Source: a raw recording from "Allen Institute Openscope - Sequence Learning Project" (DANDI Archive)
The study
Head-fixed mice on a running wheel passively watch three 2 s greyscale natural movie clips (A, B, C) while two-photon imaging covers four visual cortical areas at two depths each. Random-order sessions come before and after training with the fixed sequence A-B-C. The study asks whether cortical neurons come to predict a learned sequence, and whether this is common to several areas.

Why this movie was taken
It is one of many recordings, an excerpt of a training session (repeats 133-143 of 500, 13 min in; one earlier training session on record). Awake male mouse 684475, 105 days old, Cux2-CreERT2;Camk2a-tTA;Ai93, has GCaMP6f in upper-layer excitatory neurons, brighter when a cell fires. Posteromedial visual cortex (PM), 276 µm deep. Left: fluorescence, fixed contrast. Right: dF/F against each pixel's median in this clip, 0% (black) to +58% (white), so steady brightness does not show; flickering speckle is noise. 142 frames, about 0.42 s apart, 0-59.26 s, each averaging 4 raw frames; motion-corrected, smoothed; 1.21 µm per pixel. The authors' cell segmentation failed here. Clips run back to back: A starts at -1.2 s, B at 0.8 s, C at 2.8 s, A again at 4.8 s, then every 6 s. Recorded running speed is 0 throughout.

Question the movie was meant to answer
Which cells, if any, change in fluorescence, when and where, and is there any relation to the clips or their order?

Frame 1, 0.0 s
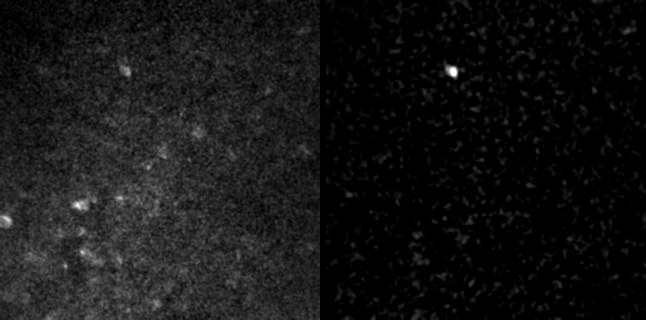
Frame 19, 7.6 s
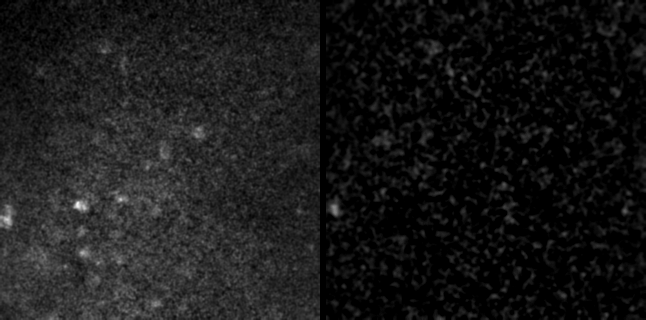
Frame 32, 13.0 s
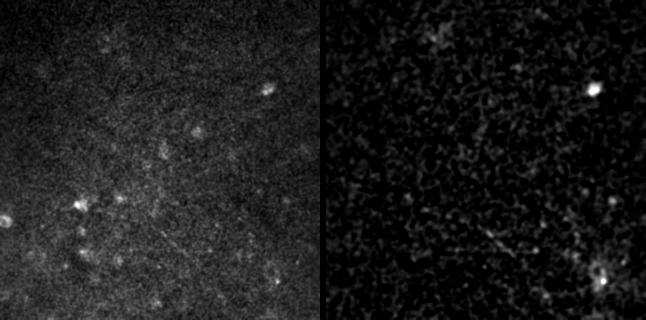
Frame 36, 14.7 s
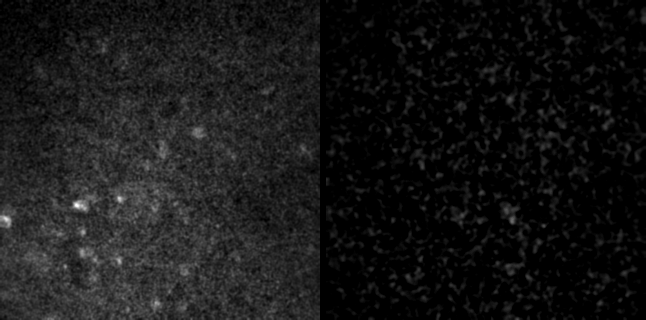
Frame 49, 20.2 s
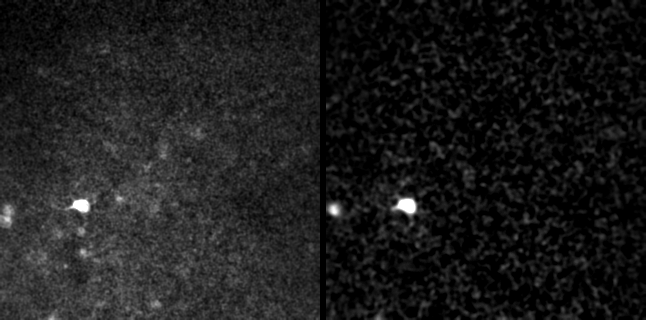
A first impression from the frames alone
The diffuse background appears to rise and fall as a whole, and looks higher mainly during B. Seen: dF/F speckle density is not constant. It is very sparse at 0.0 and 18.5 s (A), 10.1 and 21.9 s (C) and 30.3 s (late A), but dense at 13.0-13.4, 20.2, 25.6-26.1, 37.8 and 48.8 s, all in B. With a fixed scale and a per-pixel median, denser speckle means the field as a whole lies slightly above its median. Exceptions exist: B at 43.7 s is sparse, while 40.8 s (C to A) and 45.4 s (C) are dense. Inference: neuropil (many dim axons and dendrites) may carry a clip-related signal that sparse somata do not show. Screen light leaking into the detector during a brighter clip, or small focal shifts, could look the same. The notes treated the speckle only as noise.

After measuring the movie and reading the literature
Background flicker is mostly screen light leaking in
In this one-minute brain recording the faint background does brighten and dim in step with the film clips the mouse watches, but by nearly the same amount in bright and dark parts of the image, which points mainly to light from the screen reaching the detector rather than to nerve activity.

The question was whether the faint background between cells rises and falls with the film clips, and whether that might be activity of the neuropil, the mesh of axons and dendrites.

The decisive tests, against true clip luminance or with a dark screen, could not be run, so the cause below is inferred.

The rise and fall is seen. Averaged cell-free pixels fluctuate by 1.2%, and the dF/F speckle mirrors this (r 0.99). Most quoted frames, exceptions included, are as the first reader said; 21.9 and 37.8 s were less extreme. Of the 20 brightest frames 11 are in B, and 12 of the 20 dimmest in A. B exceeds A (p=0.005) but C only marginally (p=0.08). A waveform within each clip describes it better: 44% of variance, unmatched in 1000 label shuffles.

Calcium fluorescence should change in proportion to local indicator; stray light adds equal counts everywhere. Dark and bright background gain nearly equal counts (0.89-1.10) despite a 2.67-fold difference in signal above pedestal: additive fraction 0.79 (0.50-0.98), and 1.10 in the same mouse two days later. Only the uniform part detectably follows the clips. A large injected proportional signal was recovered, a quarter-size one barely.

Another mouse, with clips in random order, supplies an apparent light meter: a 61-count swing, uniform to about 3% across baseline bins, without memory of the preceding clip (0.00±0.10, where simulated 0.4-0.6 s decays give 0.37-0.58). It predicts the main trace at r 0.65 (shuffle maximum 0.52) with 0-0.10 s lag and leaves no clip-locked residual (p=0.13).

Several results limit this. Only 2 of 5 other movies are mostly additive; V1 and LM examples scale with baseline, as neuropil should, and one is mixed. That mixed movie is from the same mouse and area, lags by 0.10-0.20 s and keeps a clip-locked residual, so PM neuropil can follow clips. The light-meter waveform also resembles the V1 proportional signal (r 0.36), so likeness of waveform alone is not proof. Out-of-focus neuropil could look flat too, and fixed order prevents the history test in the main movie.

I infer that screen light is the main source in this movie (about 80%), perhaps with a minority of neuropil. The nearest paper opened, PMC12119086, describes display light giving stimulus-locked fluorescence with immediate kinetics; PMC7899518 treats stray light, screens included. No source paper was found. What is left is a caution: in at least 3 of the 6 excerpts measured, a background average can carry clip identity that need not come from neurons. Folding all 500 repeats against luminance would settle it.

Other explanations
Clip-locked in-focus neuropil calcium as the main cause here: about 10%. Against: near-uniform counts, no detectable proportional tuning, near-zero lag. As a minority component it is quite possible (CI to 50%), and it is the better account in V1 rec_16015556 (additive fraction 0.20) and LM rec_16015308 (-0.11), with rec_16014928 mixed (0.44). Out-of-focus neuropil fluorescence, also spatially flat: about 7%; it predicts slow decay and a lag. The history test excludes 0.4-0.6 s decay, but only weakly 0.2 s and only in rec_16014723; in the main movie only the 0-0.10 s lag speaks against it. Focal shift or brain motion: about 2%; predicts structure-dependent signs, while the background map is flat apart from cells; running is 0; eye and body movement unknown. Haemodynamic absorption: about 1%; multiplicative and slow. Noise or display: rejected for the modulation itself; raw panel agrees and label shuffles fail.

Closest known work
PMC12119086 (opened), the nearest: section 'Stimulation light contamination' says display light can leak into the two-photon path, giving stimulus-locked fluorescence changes with essentially immediate onset and offset, hard to shield fully, nearly solved by lighting the screen only in scanner dead time. Same proposed mechanism and kinetics; it discusses rather than measures it, in other recordings. PMC7899518 (opened by keyword): stray light, including from computer screens, corrupts multiphoton images; proposes real-time subtraction; same artefact class, its proof of principle uses beads. PMC5519560 (opened by keyword): visually driven V1 neuropil, coherent to at least 200 um; the reader's mechanism, with gratings. PMC10192216 (opened by keyword): sister OpenScope dataset, no passage on light leak found. Left as new: only the measurement that excerpts of this dataset carry it; no new biology.

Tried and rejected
Clip means alone: too coarse, the effect lies within clips. History test in the main movie and rec_16014976: discarded because fixed order makes the previous clip collinear with the current one; in rec_16014928 too noisy (-0.27±0.29). In rec_16014976 even an injected quarter-size proportional signal was invisible (r -0.03), so its null is weak. The proportional part of rec_16014723 is itself weakly clip-locked (r 0.18, p 0.04) and highest in grey (+4.3%); its baseline range is narrow (1.36-fold), and it was not pursued. The light meter does not predict LM rec_16015308 (r -0.05, p 0.68), so a leak is not seen in every recording. Averaging and excerpting: each frame averages 4 raw frames (0.37 s), which blurs onsets and limits the lag estimate; 8-bit display and lower clipping affect the dimmest pixels (those clipped in over 0.5% of frames were excluded); the pedestal was estimated from noise, and moving it by -60/+30 counts gives additive fractions 0.70/0.83. None of these would create a clip-locked signal. The excerpt holds only 10 of 500 cycles. Folding all repeats and the simultaneous planes was not possible.

